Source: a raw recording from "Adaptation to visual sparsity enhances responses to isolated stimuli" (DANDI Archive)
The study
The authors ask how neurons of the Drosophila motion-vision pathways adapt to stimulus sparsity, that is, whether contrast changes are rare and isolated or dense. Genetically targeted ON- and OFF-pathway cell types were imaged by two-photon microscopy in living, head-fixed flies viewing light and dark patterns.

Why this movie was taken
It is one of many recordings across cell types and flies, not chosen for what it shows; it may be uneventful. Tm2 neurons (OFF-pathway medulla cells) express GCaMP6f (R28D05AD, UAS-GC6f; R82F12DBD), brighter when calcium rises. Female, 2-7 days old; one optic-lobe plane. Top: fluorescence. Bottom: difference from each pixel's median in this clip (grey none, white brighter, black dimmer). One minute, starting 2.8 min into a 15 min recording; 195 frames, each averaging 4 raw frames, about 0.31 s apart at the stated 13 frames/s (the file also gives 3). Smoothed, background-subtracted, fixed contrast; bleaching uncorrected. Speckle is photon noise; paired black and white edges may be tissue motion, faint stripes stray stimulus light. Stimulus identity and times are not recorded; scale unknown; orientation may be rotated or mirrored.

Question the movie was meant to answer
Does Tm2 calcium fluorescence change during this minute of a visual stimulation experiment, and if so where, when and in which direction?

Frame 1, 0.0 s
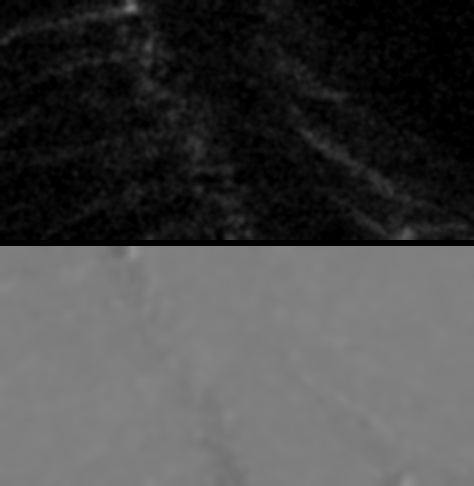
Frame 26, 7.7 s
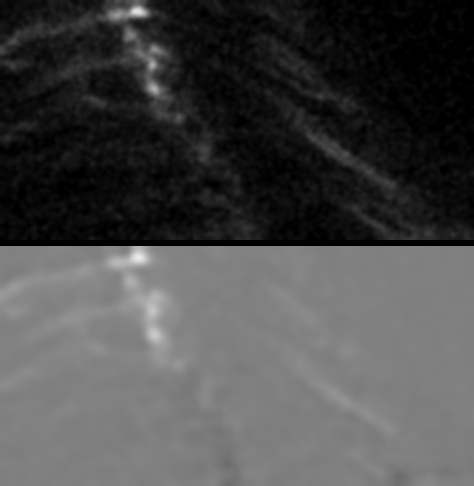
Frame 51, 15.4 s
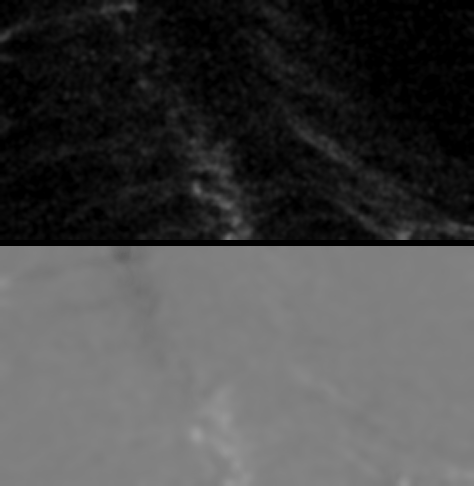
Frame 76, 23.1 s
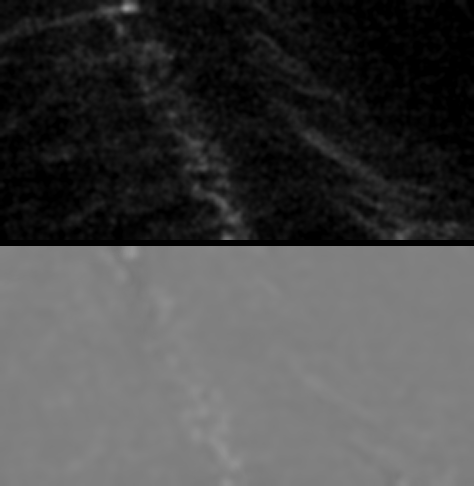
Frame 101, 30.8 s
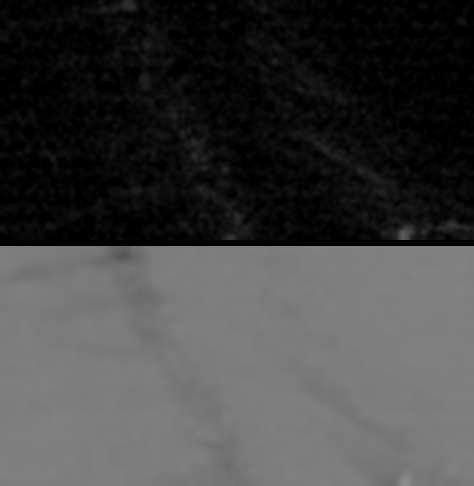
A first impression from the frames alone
Tm2 population switches from local, shifting responses to nearly band-wide runs across a quiet gap. Seen: until about 28 s only subsets of columns light (middle at 1.5 s, first end at 7.7 s, middle to far stretch at 15.1 and 16.9 s, middle at 27.1 s). After almost 4 s of quiet, most of the band is recruited in each main event (32.9, 37.2, 39.1, 40.9, 43.1, 53.8, 59.1 s). Inference: the abrupt switch after a population-wide pause looks like a change of stimulus epoch, perhaps in contrast density or spatial extent, which is the variable of the study. A change in Tm2 or L2 gain, fly state or imaging plane could add to it.

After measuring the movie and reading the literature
Fly visual neurons respond more strongly after pause
In one recording of one fly, a row of Tm2 visual neurons went from small, patchy calcium signals to signals about three times larger and much more shared along the row after a four-second silence, probably because the pattern shown to the fly changed, although no stimulus record is available to test that.

The test that would decide the cause, alignment to the stimulus log, cannot be run. What follows is one transition in one fly.

Tm2 neurons carry OFF signals column by column, so the bright band maps onto neighbouring points in the fly's view. The band is nearly silent from 28.9 to 32.3 s. Before the silence, 2 of 27 events recruit at least 80% of segments on their own scale; afterwards 11 of 19 do. Median peaks rise from 2.0 to 6.5 dF/F, and the upper response range rises in 22 of 22 segments. Distant segments also share more of their signal, 0.27 before and 0.75 after lag correction. Ranking and log scaling leave that rise in place, so it is not just larger amplitude.

The first reader's wording needs narrowing. At dF/F 1, 16 of 27 early events already cover most of the band, and at matched amplitude participation does not differ (p = 0.16). Later events are often waves: 12 of 19 start at the top, 6 at the bottom. Early events have no consistent direction, 13 of 27 top first, so the averaged lag seen in both epochs is weak evidence for one moving pattern throughout.

The likeliest cause is a programmed change of pattern across a blank screen (about 75%). The archive abstract reports that sparse stimuli drive positive responses and recruit more of the circuit, which fits a dense-to-sparse change. I give that specific reading about 45%, because contrast or feature size could do the same and only 3 of 20 later troughs fall near the resting floor.

Movement is the main concern. The image moved 5-6 raw pixels around the restart, and its structure differs modestly between epochs. Gain is graded, from 1.0 at one end of the band to 5.5 at the other, and the left neurites show the same gradient. A tilt or depth change could contribute. Against it as the whole cause, the lowest later floor is close to that of the gap and a strong response occurs before the shift ends.

Averaging four raw frames blurs waves into near-simultaneous flashes, and the one-minute excerpt holds a single gap, but neither creates a difference between epochs processed identically. Five other movies cover only the first recorded minute, so replication is untested. The source paper could not be opened. This is a sound observation with a probably ordinary cause: the experiment's own stimulus manipulation.

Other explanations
1. FOCAL-PLANE OR POSITION CHANGE (about 15% as main cause; a likely contributor). Depth cannot be tested in one plane. For: a 5-6 raw px shift at the restart; aligned image structure r about 0.91-0.97 within each epoch but 0.80-0.89 between them; gain graded from 1.0 to 5.5 along the band, with left neurites graded the same way. Against: the lowest later trough, 96.5 raw at 53.2 s, is close to the gap floor of about 90, so labelled tissue has not tripled, though few later troughs are this low; the response at frame 108 (dF/F 5.8) precedes the end of the shift; in the early epoch displacement does not predict activity (rho 0.14, p = 0.16), although later it does weakly (rho 0.32, p = 0.003); movement alone would not silence the band.

2. CHANGE IN GAIN OR FLY STATE with an unchanged stimulus (about 8%). For: sideways jitter falls from SD 1.9 to 0.9 px between epochs. Against: the abrupt whole-band silence, and a rise in correlation that survives ranking and log scaling, so it is more than simple scaling.

3. CONTRAST OR SPATIAL SCALE RATHER THAN SPARSITY (about 30%, inside the stimulus-change total). Not separable from sparsity without the log. Strict full-field flashes are disfavoured by the averaged 0.28 s lag in the later epoch, but 6 of 19 events run the other way.

4. DISPLAY, NOISE OR BLEACHING (under 2%). Contrast is fixed, gap noise is small and the signal rises.

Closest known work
- Dandiset 001205 record and abstract (opened), the nearest result: same study; sparsity changes responses and recruitment in early visual neurons. Differs: no traces or stimulus times seen. Left as new: only a description of one unlabelled transition in one fly.
- PMC8371135 (passages opened), the nearest paper opened: Tm2, Tm9 and CT1 carry ON as well as OFF information to T5; Tm9 receptive-field width depends on noise versus isolated bars. Differs: widths are for Tm9, and the passages read show no switch across a blank.
- PMC11450186 (passages opened): Tm2 and Tm4 contrast responses vary with luminance; Tm1 and Tm9 show luminance gain control. Differs: luminance rather than sparsity, drifting gratings, axon terminals.
- PMC7003801 (contrast adaptation; seen only in a reference list): could not be opened, so a lead only.

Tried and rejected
- One threshold for recruitment: depends on amplitude, so own-scale counts, ranked and lag-corrected correlations were added.
- Same-direction travel in both epochs, kept in my first draft: event-by-event lags do not support it for the early epoch.
- Later events falling back to baseline, also in the draft: true for only 3 of 20 troughs below dF/F 0.4.
- Dark corner as a stimulus readout, and a repeated pattern across the gap: neither found.
- Motion as sole driver: no relation early, weak relation later.
- Replication in five other movies: wrong part of the recording.
- 0.31 s averaging: each sweep is blurred, and raw frames were not available to undo this.

